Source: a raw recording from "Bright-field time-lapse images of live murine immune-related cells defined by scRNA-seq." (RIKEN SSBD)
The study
Single live mouse cells were filmed, then isolated by an automated cell picker and profiled by single-cell RNA sequencing, which gave each cell its type. One set covers three cell lines (T cell, leukemia, hematopoietic progenitor); another covers primary blood CD4+ T, CD8+ T and B cells.

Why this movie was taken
It is one of many recordings in a collection pairing the appearance of live cells with their sequencing-defined type, and was not chosen for a particular event. This cell was assigned to the leukemia line; the lines were apparently imaged as a mixture (inferred from the file name). Greyscale transmitted light, one focal plane, Nikon Ti2-E, 20x objective. There is no reporter: brightness is optical contrast and depends on focus. 30 frames, 1 min apart, 0 to 29 min. The field is a 32 x 32 µm crop, enlarged 4x to 0.08 µm per pixel, with fixed contrast and no frames dropped or averaged. The crop appears re-centred on the cell in each frame (inferred), so travel across the dish cannot be read. Any other cell in view is of unknown type. No treatment or control is recorded; medium, temperature and substrate are unknown.

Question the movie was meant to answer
No specific question is recorded; what can be seen of this cell's shape, outline and internal texture over 29 min, and do they change?

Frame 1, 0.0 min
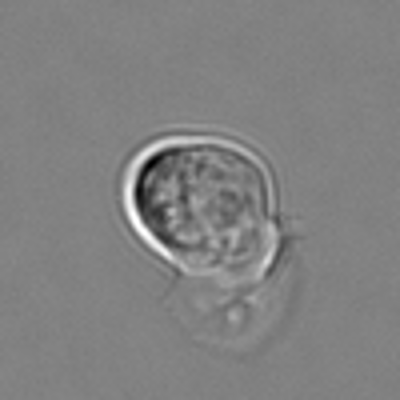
This is a single mouse leukemia-line cell, its type assigned by RNA sequencing after filming. Blood-lineage cells like this generally have a large nucleus inside a thin shell of cytoplasm, with an actomyosin cortex under the membrane. Cortical tension rounds the cell. Where actin polymerises against the membrane, the cell can push out a thin lamella, and where the membrane comes away from the cortex, pressure can inflate a bleb. With no label, contrast comes from refractive index, thickness and focus, so neither actin nor the nucleus is identified directly. The recording asks whether this cell's form and interior change over 29 minutes.

The cell is already polarised. Its body, about 12 µm across, is thick and rounded with a smooth, strongly refracting edge on most sides, which suggests an intact membrane under tension. On one side that edge breaks, and a faint fan extends about 6 µm beyond the body, carrying a small granule or vesicle. Its low contrast suggests a thin, organelle-poor lamella spread on the substrate, although a dilute, fluid-filled bleb could look similar; its dynamics should help separate them. The body is mottled, probably with organelles and vesicles over the nucleus, whose boundary I cannot trace. One frame cannot show whether the fan is advancing or retracting.

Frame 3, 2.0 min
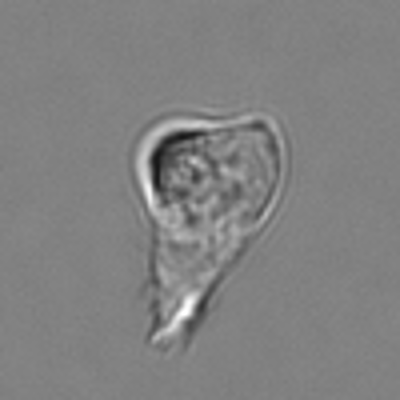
The cell is rapidly remodelling its cortex and redistributing cytoplasm, passing from a rounded body with a fan to a tapered form about 19 µm long. By 1 min the broad fan has mostly gone, leaving a small faint remnant, while fine spikes about 3 µm long, either filopodia or retraction fibres, project from a neighbouring side. By 2 min those spikes have disappeared beneath a smooth edge, and the cell has drawn out on the former fan side. Mottled cytoplasm enters this extension, so it is thicker than the original fan. A ring-like outline about 3 µm wide, perhaps a vesicle or nucleolus, shows near mid-body at 1 min but cannot be picked out once the cell stretches.

The extension's straight flanks and narrow, ragged end suggest tension between the body and an adhesion, probably with actomyosin contraction. The bright ridge near the tip could be a membrane fold or ruffle. The fan's loss within a minute fits a collapsing lamella, but a bleb could also retract that fast. Because the crop follows the cell, the extension could be either a leading pseudopod or a trailing tail.

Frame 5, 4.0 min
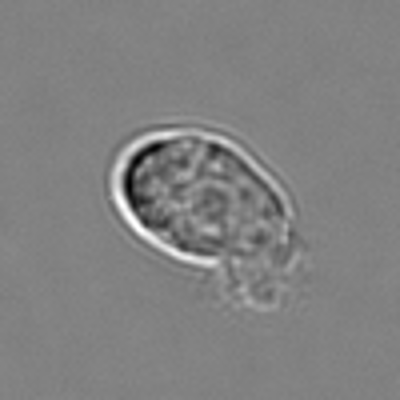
The cell keeps its protrusive activity at one end while rapidly replacing one protrusion with another. By 3 min the tapered extension has been drawn in, leaving a blunt, nearly straight edge, and a new fan about 6–7 µm long spreads from one corner. Its smooth rim, organelle-poor interior and radiating folds favour an actin-supported lamella over a fluid-filled bleb, though actin itself is not seen. By 4 min the fan is gone and a short, ragged, granular protrusion occupies that end, probably folded membrane or ruffles as the lamella collapses; small blebs could look similar.

The rest of the cell has become a smooth oval about 15 µm long, consistent with cortical tension restoring its contour once the extension released or contracted. Its loss within a minute argues against a long-lived tail. Granular cytoplasm shifts with each shape. The faint central ring about 3 µm wide, last clear at 1 min, shows again at 4 min, so it may be a lasting structure such as a vesicle or nucleolus that comes and goes with focus and cell height.

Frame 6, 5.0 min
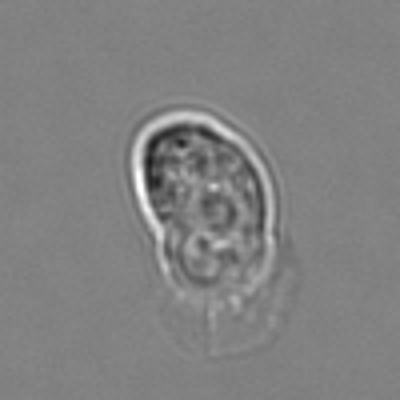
The cell has spread a broad lamella again from the end that was ragged a minute ago, so this end keeps its protrusive identity while each protrusion is short-lived. The new sheet is about 11–12 µm wide and reaches 5 µm beyond the body. Its thin rim, near-empty interior and straight radial fold again favour actin-driven spreading over a bleb. The ragged membrane at 4 min may therefore have been ruffling before this extension, rather than simply a collapsing lamella.

The body is following. Shallow indentations on opposite flanks now separate a thick, strongly refracting rear from a lower-contrast front into which granular cytoplasm extends. Cortical contraction behind the front could be pushing cytoplasm forward, but a front flattening onto the substrate would look similar. The body's long axis has also swung toward the new lamella.

The central ring of about 3 µm persists and is sharper, making a real vesicle or nuclear feature more likely than a passing focus effect. A second, larger rounded outline, about 4 µm wide, now fills the low-contrast front and is equally unidentified.

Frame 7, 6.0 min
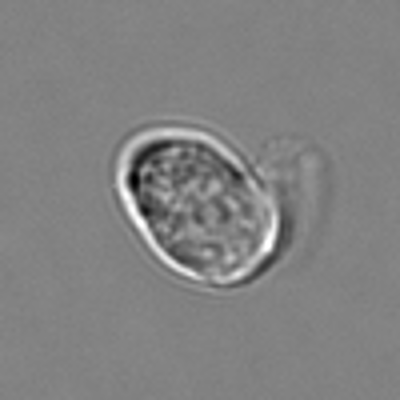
The cell has given up the broad lamella at its end and now carries a thin protrusion on the adjoining flank, so its active membrane has shifted roughly 80–90° around the outline within a minute. The former front has regained a smooth, strongly refracting edge and the flank indentations are gone, consistent with cortical tension rounding that end as the sheet withdrew. The thick rear still faces away from both sheets, so the cell seems to protrude anywhere across its front half rather than from one fixed point, with its overall polarity kept.

The new sheet reaches about 5 µm from the flank, with a faint curved fold or ruffle and a ragged near edge. Since the previous lamella already wrapped partly onto this side, actin assembly may have spread sideways while the old portion collapsed. A separate new protrusion or swivelling of the body, whose long axis has also turned, could look similar at one-minute sampling.

Granular cytoplasm has redistributed within the oval, and the rounded outline in the former front is lost. The central ring persists only as broken arcs, so its identity remains open.

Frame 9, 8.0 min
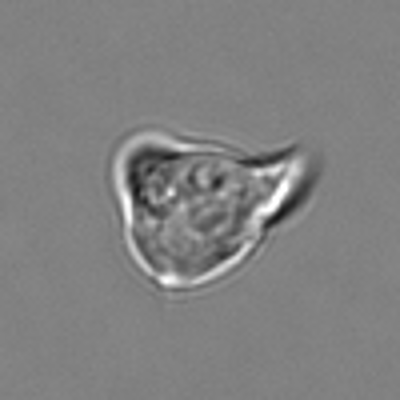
The cell bulges on the side where the thin sheet lay, then pulls itself into a three-cornered form, so cytoplasm probably follows protrusion here, although re-centring hides any movement of the whole body. By 7 min that flank has a smooth, organelle-poor margin crossed by fine arcs, probably membrane folds or the filled-in sheet. Next to it an intensely refracting ridge with dark membrane outside it marks an edge lifted or folded out of the focal plane. Coarse granules stay toward the thick, strongly refracting rear, and only a small fan about 2–3 µm long remains outside the body, at a neighbouring corner.

By 8 min that fan is gone. A flared extension about 5 µm long has formed on the bulged side, edged by a strongly refracting ridge like the one at 2 min, probably a ruffle or fold lifting out of focus. The concave margins beside the extension and rear fit cortical tension between protruding or anchored corners, although adhesion is not visible.

The 3 µm ring sharpens at 7 min and becomes a faint, flattened oval at 8 min. Its recurrence favours a real, deformable structure, but does not identify it as vesicle or nuclear feature.

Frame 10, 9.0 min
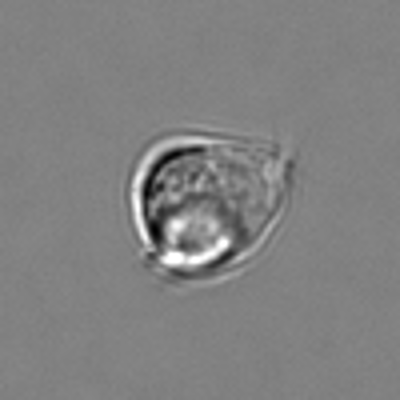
The cell has drawn in its three corners and contracted into a compact teardrop about 13 µm long, probably as cortical tension pulled the flared extension back. Only a low-contrast, ragged corner remains where that extension stood, and the concave margins have become convex or nearly straight.

As its footprint shrank, the cell probably thickened: a new rounded feature about 6 µm across now sits on one flank, with a strongly refracting crescent along its outer side and a dark border toward the granular cytoplasm. A thin, smooth margin continues about 1–2 µm outside the crescent, so the feature overlaps the cell rather than forming its edge. It may be an upper-surface bleb or a curled, cup-like ruffle above a flatter margin; a ruffle closing into a macropinosome, or the nucleus bulging upward, could look similar in one focal plane.

Granules remain crowded between this feature and the thick rear. The 3 µm ring can no longer be picked out, so its identity stays open.

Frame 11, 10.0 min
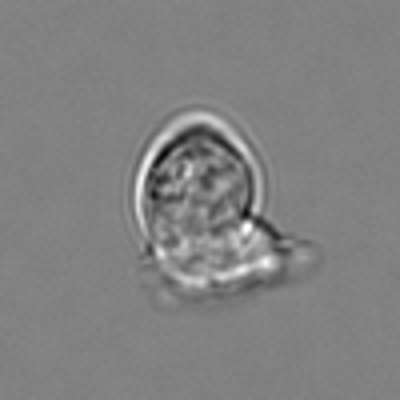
The cell has shifted its protrusive activity to the flank that carried the rounded feature, and has withdrawn the ragged corner left from the earlier extension. A faint skirt reaches about 2 µm beyond this flank and flares into a foot 4–5 µm past the body at one end, probably a thin lamella. The thick, strongly refracting rear, present since the start, has swung by roughly 40° and narrowed into a smooth dome opposite the skirt, consistent with cortical tension there. A sharp notch where dome meets foot suggests local contraction or a membrane fold.

The 6 µm feature has gone within the minute, and granular cytoplasm occupies its place. That makes a bulging nucleus or a finished macropinosome less likely, since either would probably persist, although focus could hide one. A bright ridge now runs along the same flank, so the feature was more likely a ruffle or bleb that flattened or unfolded, perhaps giving membrane to the new margin. One-minute sampling does not show that transition.

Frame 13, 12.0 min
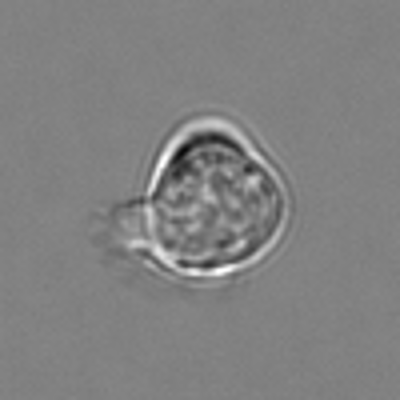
The cell withdraws the foot on one flank and then puts out a new protrusion from a different flank. By 11 min the skirt and foot have narrowed into a taper ending in a stiff, straight spike about 3–4 µm long. Because the spike lies where the foot was and the body's flank runs straight into it, it is probably a retraction fibre or folded lamella under tension, though a filopodium could look similar. By 12 min the spike is gone and that side is smoothly rounded, as cortical tension would produce after the tip let go.

The new protrusion arises about 115–125° around the outline from the spike and reaches about 5 µm, with folded margins and a faint, ragged tip, so it is probably a ruffling lamella. The body's edge continues across its base and granules stay out, so thick cytoplasm has not followed it. The strongly refracting dome kept its place to within about 15°, which makes a relocated protrusion likelier than a swivelled cell. A ring-like feature reappears at 11 min but is not traceable at 12 min.

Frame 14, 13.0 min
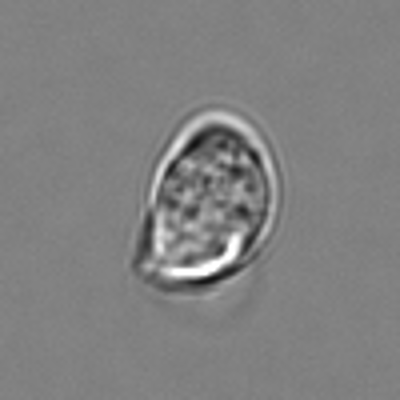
The cell has pulled in most of its side protrusion and reorganised the end opposite the dome, so the 12 min lamella has not led the body sideways. Of its 5 µm reach, only a pointed corner about 2 µm long remains, slightly nearer that end. It is probably the collapsed or swept-back base of the lamella, though a new small protrusion could look similar.

The body has narrowed from about 11 to 10 µm and lengthened to about 14 µm, probably by cortical contraction across its flanks, while the dome persists as the most stable part. At the opposite end, a thick, strongly refracting ridge now curves just inside the margin, with a dark band outside it. This reverses the dome's edge contrast, so the membrane there probably lies at a different height, as a ruffle or fold; a shallow bleb is possible. A very faint crescent beyond may be a thin sheet or out-of-focus halo.

Granules fill the oval up to the ridge, and no ring is traceable.

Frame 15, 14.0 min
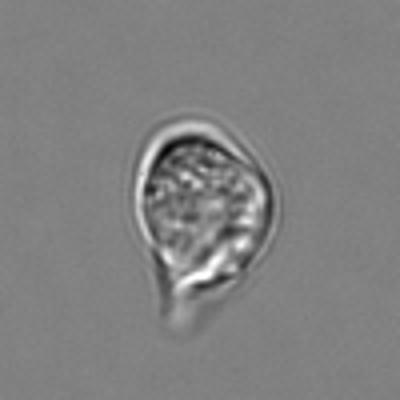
The cell has pushed or drawn out a narrow, faint foot from the end opposite the dome, beside the former pointed corner. The foot reaches about 4 µm beyond the body and has a straight flank on one side and a fading, sloping edge on the other. Granules stay out of it, which fits a thin lamella. It lies where the faint crescent was at 13 min, so that crescent was more likely a thin sheet than a halo, although a tether left by the retracting corner could look similar.

The thick ridge has shortened and now runs into the foot's base, beside a row of bright patches. The adjoining flank bulges into a blunt corner, and its edge has switched to the ridge's reversed contrast. Folded or lifted membrane has therefore probably spread along that flank, though a change in tilt or focus is possible. The body has widened again to about 11 µm, so the narrowing was brief, while the dome and opposite flank stay smooth, consistent with cortical tension there. Granules have rearranged, and no ring is traceable.

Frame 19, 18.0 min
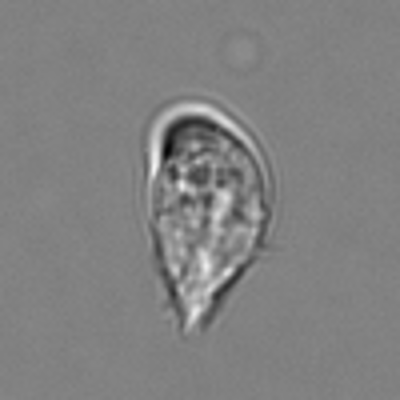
The cell again cycles through short-lived protrusions in the half opposite the dome, then lets cytoplasm fill one of them. By 15 min the foot has withdrawn, leaving a ragged corner with fine spikes nearby and a faint skirt. By 16 min a flared sheet with a strongly refracting ridge stands on the adjoining flank, while a thin strand about 3 µm long remains near the old foot, probably a retraction fibre.

By 17 min both are gone, and a pleated stalk about 5 µm long projects opposite the dome. Its bright ridge runs well into the body's outline, so it is probably a membrane fold gathered under tension. By 18 min granular cytoplasm occupies a broad taper there, and the cell has lengthened to about 18 µm, resembling the 2 min form. Contraction around the dome could push cytoplasm in, but pulling against an anchored tip would look similar.

As with the thick rear of the first minutes, the dome stays clear of protrusions through all of these changes. The cell's polarity axis is therefore much steadier than any single protrusion, although its direction of travel remains unknown.

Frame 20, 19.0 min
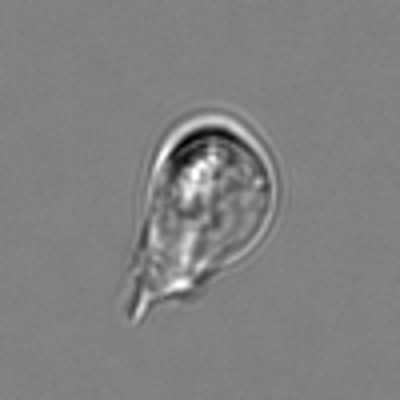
The cell is drawing cytoplasm back out of its taper, leaving a thin, stiff spike about 3 µm long at one corner. The granular body shortens to about 14 µm and ends in a blunt base edged by a strongly refracting ridge, probably membrane gathered into a fold or ruffle as the taper emptied. The spike continues the line of the straight, stretched flank, as at 11 min, so it is probably a retraction fibre or folded membrane still held at its tip. That slightly favours pulling against an anchor at 18 min, although a newly formed filopodium could look similar.

The opposite flank has lost its notch and fine spike and now bulges smoothly, consistent with cortical tension and returning cytoplasm rounding it out. Beneath this flank the texture is finer, with faint curved lines, while a bright, coarse cluster has appeared nearer the dome. Organelles have probably been displaced, although altered thickness or focus could contribute. The dome itself persists.

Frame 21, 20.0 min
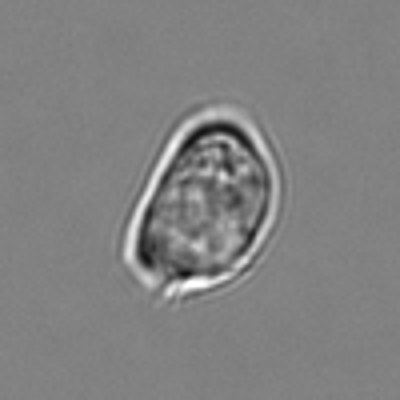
The cell has released or reabsorbed its spike and closed most of its active end, so this protrusion cycle finishes in a compact, asymmetric oval about 14 µm long. The formerly stretched flank and the corner at the spike's base now have a smooth, strongly refracting edge, and that corner has filled out slightly. Cortical tension and returning cytoplasm probably rounded and thickened this end once the tip let go, although a focus shift could strengthen the edge. A retraction fibre snapping back fits, but a filopodium could also vanish within a minute.

Closure is incomplete: a small notch remains near the old spike base, beside a bright ridge with a frayed end. Membrane there is probably still folded or ruffled, though a local adhesion could also hold it.

The dome persists but has narrowed. The coarse cluster beneath it has dispersed or left focus, leaving more even granules and a few fine arcs, so that organelle grouping was transient or depended on cell height.

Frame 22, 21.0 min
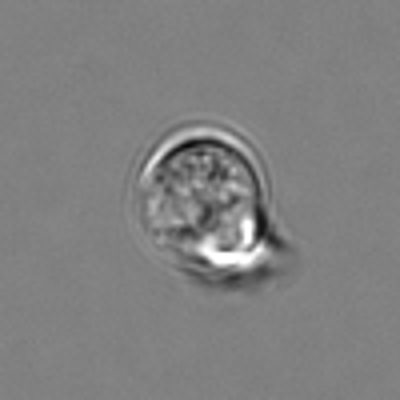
The cell has contracted into a nearly round body about 10–11 µm across and gathered or raised membrane at one corner of its active end. Its visible footprint has shrunk sharply within a minute, so it has probably thickened as cortical tension pulled the elongated body in, perhaps after losing attachment. The notch and old spike base have disappeared, and activity now lies toward the opposite flank.

There, an intensely refracting, angular ridge encloses a pocket about 2–3 µm wide, with a blurred skirt reaching 2–3 µm beyond. This fits a folded or cup-shaped ruffle rising out of the focal plane, as I suspected at 9 min; a bleb is possible, and no closed vesicle shows that the cell has taken up fluid.

The dome persists as a broader arc, but the edge beside the former spike has nearly lost its contrast while granules still fill that side. That margin has therefore probably tilted or changed height rather than opened. The granules are rearranged, consistent with cytoplasm moving during rounding.

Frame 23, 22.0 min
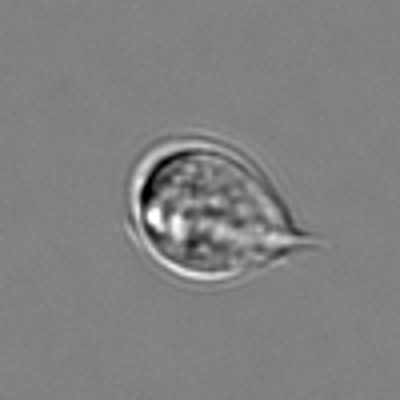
The cell has drawn its ruffled corner into a single narrow spike and pulled out of its rounded form into a teardrop, with a body about 12–13 µm long. The angular ridge, its pocket and the blurred skirt have gone, and a tapering spike about 3 µm long projects from that same region. A bright streak runs from the spike into the body between converging flanks, so membrane there is probably gathered into a fold under tension. As at 11 and 19 min, this favours a retraction fibre held at its tip, although a new filopodium could look similar. If it is held, the rounding at 21 min did not reflect complete detachment.

The margin that had lost contrast is strongly refracting again, supporting a temporary change in tilt or height. The dome now faces away from the spike. Just inside it lie two bright bodies about 1 µm wide, probably vesicles or granules brought into focus as the cytoplasm shifted; no vesicle can be traced from the former pocket.

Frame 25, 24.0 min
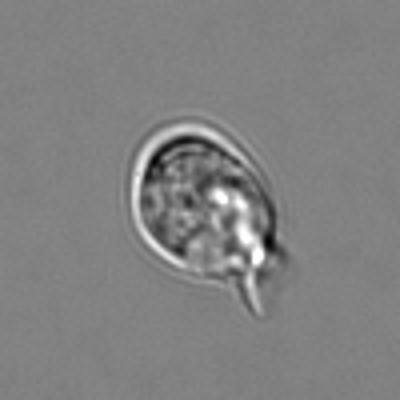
The cell opens its narrow spike end into a flared sheet, then gathers that end into a spike again, so membrane is being repeatedly spread and folded at one site. By 23 min a blurred sheet about 4 µm long, with dark, diverging edges, stands where the spike was, and an intensely refracting knot has formed at its base. This is probably a ruffle or lamella partly lifted out of focus. By 24 min most of it has gone, leaving a faint remnant beside a curved spike about 4 µm long that points from the sheet's flank side.

A bright, beaded ridge runs from this spike about 6 µm back over or into the body, so the spike is probably collapsed, folded sheet rather than a new filopodium. The reopening weakens my 22 min reading of a retraction fibre held at its tip.

The dome stays smooth opposite. The two bright bodies beneath it have moved or left focus, so they cannot be followed as vesicles.

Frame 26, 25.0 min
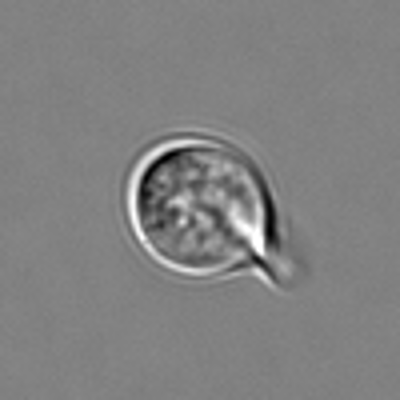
The cell has rounded its body and gathered its active membrane into one short stalk, so cortical tension is probably winning everywhere except at this site. The body is now nearly circular, 11–12 µm across, and the blurred, uneven margin beside the old spike has closed into a smooth, strongly refracting edge continuous with the dome.

The curved spike has been replaced by a straighter stalk about 3–4 µm long, pointing more directly away from the body. It has paired dark and bright edges and a faint, blurred flap alongside. This supports a folded sheet, partly out of focus, over a simple filopodium, although a new protrusion at the same base is possible. The beaded ridge has shortened to about 4 µm and now meets the flank's inner edge in a wedge at the stalk base, as membrane pleats converging there would.

The other flank has reversed edge contrast, so its surface is probably tilted. Granules have spread more evenly, consistent with cytoplasm returning during rounding.

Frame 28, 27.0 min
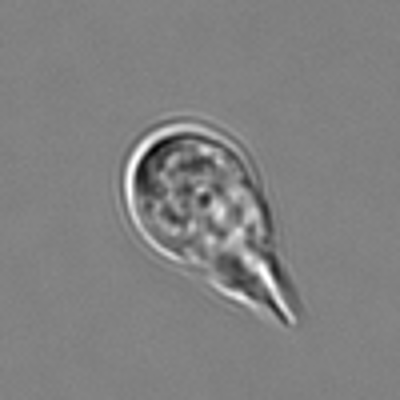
The cell draws in its stalk completely and then extends again from the same region, so its polarity axis outlasts the protrusion. At 26 min it is compact, about 12 µm across, with only a small notch near the old stalk base. Cortical tension probably closed this site too, storing membrane as folds. Intensely refracting patches and an angular dark border inside the dome suggest a raised, folded or tilted surface, although a focus change could contribute. Even the dome's smooth surface is therefore not constant.

By 27 min the cell has lengthened to about 19 µm and the dome is smooth again. Mottled cytoplasm enters the taper's base, and a straight ridge about 6–7 µm long runs to its tip, probably a membrane pleat under tension. This repeats the 2 and 18 min form, but whether the tip was pushed out or the body pulled away from it remains unresolved. A small dark-centred spot near mid-body may be a vesicle, but is too small to equate with the earlier 3 µm ring.

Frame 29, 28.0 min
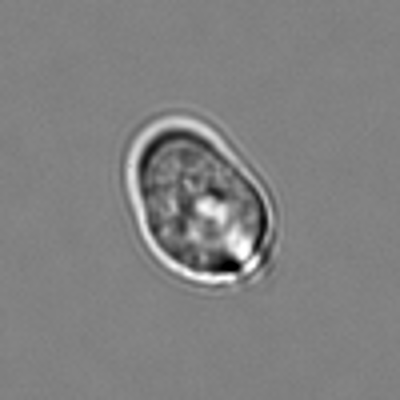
The cell has pulled its taper back into the body within a minute, shortening from about 19 to 14 µm and ending as a smooth, lopsided oval. Cortical tension probably drew the extension in once its tip let go or its actin support collapsed. Nearly the whole margin is now strongly refracting, including the flank that had reversed contrast, consistent with a thicker, rounder cell, although a focus shift could also broaden the edge.

The old taper site has not fully closed. An intense bright-and-dark knot breaks the margin there, with only a faint flap outside, so the long pleat has probably been compacted into folds at its base, much as at 26 min. These folds could supply membrane for another extension.

One flank is slightly flattened or indented, perhaps by uneven cortical contraction. Granules look finer around a new bright patch about 2 µm wide at mid-body, which could be an organelle cluster or a raised surface fold; the 27 min spot cannot be followed into it.

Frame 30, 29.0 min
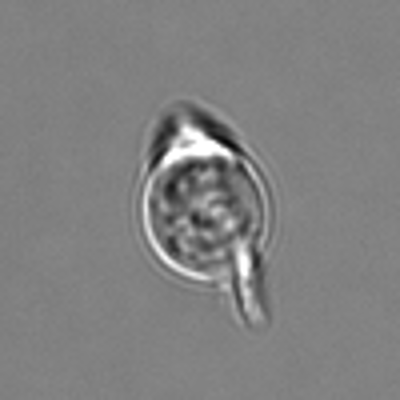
The cell is now active at both ends, extending a stalk from the folded knot while reshaping its usually smooth dome into a pointed cap. The stalk, about 2 µm wide, reaches 3–4 µm outside and runs a similar distance back over or under the body. It rises where the knot sat, so stored folds probably supplied it, and its paired edges again fit a pleated sheet better than a filopodium.

The granular body has rounded to about 10 µm, and the cap beyond it, some 4 µm tall, lacks visible granules. Its intense interior and dark outer border suggest a raised ruffle or thick, organelle-poor protrusion; a bleb, or a dome tilted out of focus, could look similar. The 26 min patches there may have been an earlier, smaller version, so the dome is not simply a passive end. It could even be a front with the stalk as tail, but travel is unreadable.

Over 29 minutes, form and texture changed almost every minute, while one axis held: until this frame every clear protrusion arose from the half of the outline facing away from the thick rear or dome.

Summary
This leukemia-line cell repeatedly extends and withdraws its membrane, probably through a contest between actin-driven protrusion and actomyosin cortical tension; neither is labelled. It began with a rounded body and a faint fan (0 min), lengthened to about 19 µm (2 min), then spread and lost new lamellae (3–6 min). It bulged where a sheet had been (7 min) and became three-cornered (8 min) before contracting (9 min).

From the first frame a thick, strongly refracting rear stayed free of protrusions, narrowing into a smooth dome by 10 min, while the half facing away made the fans, ruffles, spikes and tapers. Granular cytoplasm entered tapers at 18 and 27 min, and each shortened within a minute. The cell was nearly round at 21 min, a spiked teardrop at 22 min and compact at 26 min. Broad thin sheets dominated early; from about 17 min pleated stalks, spikes and folds did. At 29 min a stalk stood at the usual active end while the dome became a pointed cap.

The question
The movie answers clearly for shape and outline: both changed in almost every interval. The body ranged from nearly round, 10–11 µm across (21 min), to tapered, about 19 µm long (2, 27 min), and its margin alternated between smooth, strongly refracting edges and sheets, folds or spikes.

It answers only partly for internal texture. The mottling rearranged throughout, and contrast over the body rose by about 40% from the first to the last ten minutes while the rear rim stayed about equally bright. More folded membrane is therefore likelier than focus drift alone. No organelle could be followed reliably, and the 3 µm ring (1 and 4–8 min) remains unidentified. Of three other leukemia-line recordings compared, two show the same rapid turnover of sheets and spikes opposite a persistent knob, and one stays round; two T-line cells stay nearly round without fans. The behaviour is thus shared but not universal in this line. Re-centring hides migration.

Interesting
1. Protrusions kept to one half of the outline from 0 to 28 min, although each usually lasted a minute or so. The cell may hold a stable front–rear polarity, as migrating leukocytes do with a lamellipodium and a uropod (PMC2808253) and as some chronic lymphocytic leukemia cells do spontaneously (PMC7010256). Fairly confident of the axis; less of its direction, since this cell has no distinct knob and uneven illumination could accent one edge. Uncropped imaging with actin, myosin and centrosome reporters would show which end leads.

2. Spikes and stalks often followed sheets and joined ridges overlying the body (17, 22–25, 28–29 min). They may be pleated lamellae that store membrane, rather than filopodia. Moderately confident for 23–25 min, less for the rest. Membrane-labelled volumetric imaging every few seconds would show whether sheets fold and reopen.

3. The granule-poor cap at 29 min may be a ruffle, a bleb or the start of a polarity reversal. Low confidence, as it appears in the last frame only. Longer filming with membrane and actin labels would separate these: a bleb should initially lack cortical actin, whereas a ruffle should contain it.

